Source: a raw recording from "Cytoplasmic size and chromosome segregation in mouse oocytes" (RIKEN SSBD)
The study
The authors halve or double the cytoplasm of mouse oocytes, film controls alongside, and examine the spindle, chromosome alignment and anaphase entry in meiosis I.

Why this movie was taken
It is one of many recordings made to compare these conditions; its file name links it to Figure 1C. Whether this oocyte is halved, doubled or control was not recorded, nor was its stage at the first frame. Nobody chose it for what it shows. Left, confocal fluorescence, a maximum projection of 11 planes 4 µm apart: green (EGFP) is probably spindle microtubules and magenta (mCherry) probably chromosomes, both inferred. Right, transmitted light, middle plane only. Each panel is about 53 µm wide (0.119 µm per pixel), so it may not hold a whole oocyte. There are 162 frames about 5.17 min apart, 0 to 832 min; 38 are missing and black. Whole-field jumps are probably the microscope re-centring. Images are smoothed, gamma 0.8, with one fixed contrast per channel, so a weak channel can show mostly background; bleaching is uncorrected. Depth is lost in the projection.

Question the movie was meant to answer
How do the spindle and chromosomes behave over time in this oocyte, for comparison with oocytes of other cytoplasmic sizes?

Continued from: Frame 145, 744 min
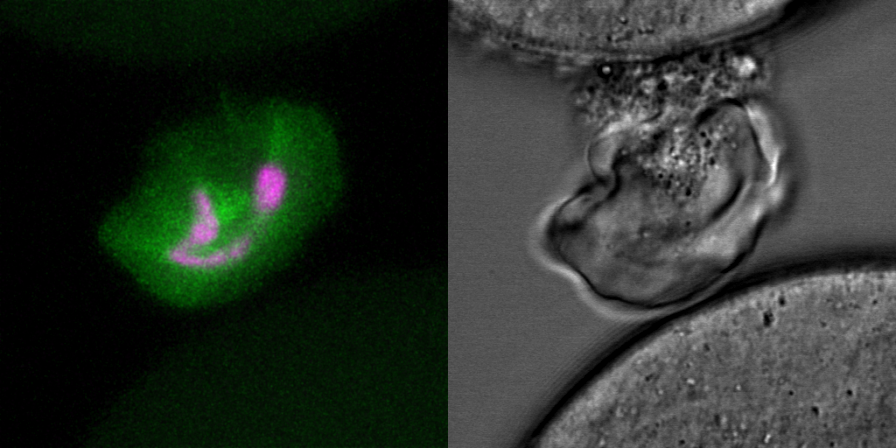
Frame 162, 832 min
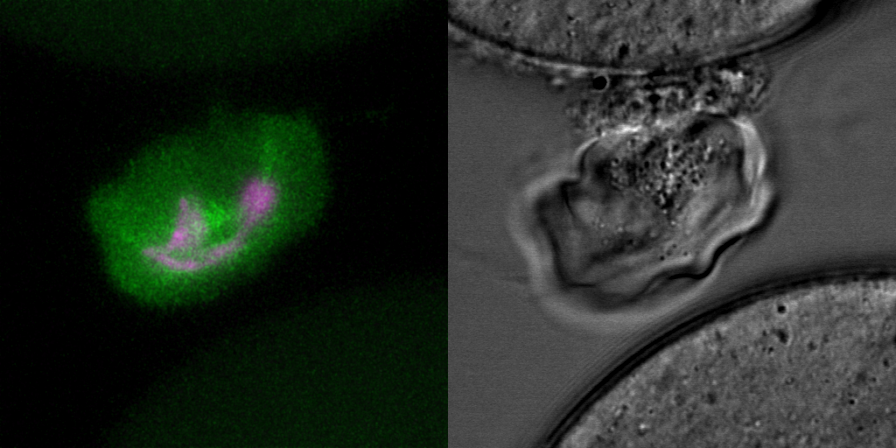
The polar body keeps its chromatin as a bent ribbon about seven hours after anaphase I, so neither a rounded nucleus nor a bipolar spindle has formed by the end of the movie. The ribbon and its end cluster alternate between crisp and blurred from frame to frame, and the cluster is still bright at 822 min, so its soft, dim look at 832 min is probably focus or depth rather than decondensation. The microtubule marker stays enriched in the hollow of the V and in a streak beyond the end cluster, probably as a few chromatin-associated microtubules.

The polar body's cortex facing the neighbouring cell changes more clearly: in the middle plane it becomes scalloped from 760 min, and the notches persist while the gap there widens. Local contraction may be wrinkling it. The projected area falls by only about 3%, so a large loss of volume is unlikely, although focus shifts and the neighbour moves. Granules stay clustered toward the division site.

The faint thread is seen repeatedly at the same place, most clearly at 744-755 and 796-827 min, favouring one structure drifting in depth, perhaps a midbody arm; abscission remains unproven. The oocyte's meiosis II spindle stays out of view, so its metaphase II alignment cannot be judged.

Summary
A fully grown mouse oocyte resumed meiosis and divided its homologous chromosomes without centrosomes. Its germinal vesicle broke down between 41 and 57 min. Probable microtubules then formed a ball among the condensed chromosomes (114 min), became a barrel of about 35 × 20 µm by 217 min, and moved most bivalents to the equator by 310 min, with some straying again around 351-367 min. Kinesin sorting and kinetochore pulling probably drove this, as known from other work.

Homologues separated between 398 and 408 min, probably through APC/C and separase. The spindle lengthened while the cortex furrowed, and a first polar body was pinched off around the midzone by 434-444 min. Final abscission was never seen, and a faint thread toward the oocyte recurred until 827 min. By 517-532 min the oocyte's chromosomes were separate again in a new microtubule mass, without a visible interphase nucleus. The polar body lost its half-spindle by 594 min but kept a bent chromatin ribbon to 832 min.

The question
The movie answers this partly. Meiosis I is clear: a ball (114 min), a bipolar spindle about 33-35 µm long (217-382 min), and an uneven congression in which the chromosome band spanned about 12 µm along the axis at 315 min, 16 µm at 351 min and 10 µm at 398 min, its tightest, with one or two bivalents still off-line. Anaphase followed by 408 min, 5.7-6.1 h after germinal vesicle breakdown. The separated sets show no obvious laggards at 408 or 444 min, although the projection and 4 µm steps could hide errors. Meiosis II is seen only as unaligned prometaphase (532-599 min) before its spindle leaves view. Two other oocytes of the set, measured the same way, had metaphase I spindles of about 25-28 µm, and the one that divided had a band of similar width just before anaphase. This oocyte's longer spindle would fit a larger cytoplasm, but with every size class unrecorded and the cell cropped, no effect of cytoplasmic volume can be shown.

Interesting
1. The oocyte entered anaphase within about 10 min of its best alignment, with one or two bivalents still off-line. The checkpoint may tolerate them, since its response to a few misaligned bivalents is reported to be weak in mouse oocytes (PMC3898714), or they may have been properly attached while oscillating. The timing is fairly sure, the cause is not. Kinetochore tracking with Mad2 imaging, with and without Mps1 inhibition, would test this.

2. The sister cells diverged. The oocyte was building a second spindle by 532 min, while the polar body kept its old half-spindle beyond then and its chromatin later formed neither nucleus nor bipolar spindle. The polar body may lack sufficient Cdk1 activity or organizing centres. The divergence is clear, the mechanism a guess. A Cdk1 sensor, pericentrin labelling and a nuclear-import reporter in both cells would help.

3. The polar body received largely clear cytoplasm, with granules later clustered near the division site (594-832 min), matching the granule-poor spindle zone at 274 min. The spindle may partition organelles; I am moderately confident, because transmitted light shows one plane. Labelled mitochondria and vesicles, imaged in three dimensions with spindle size altered, would test it.

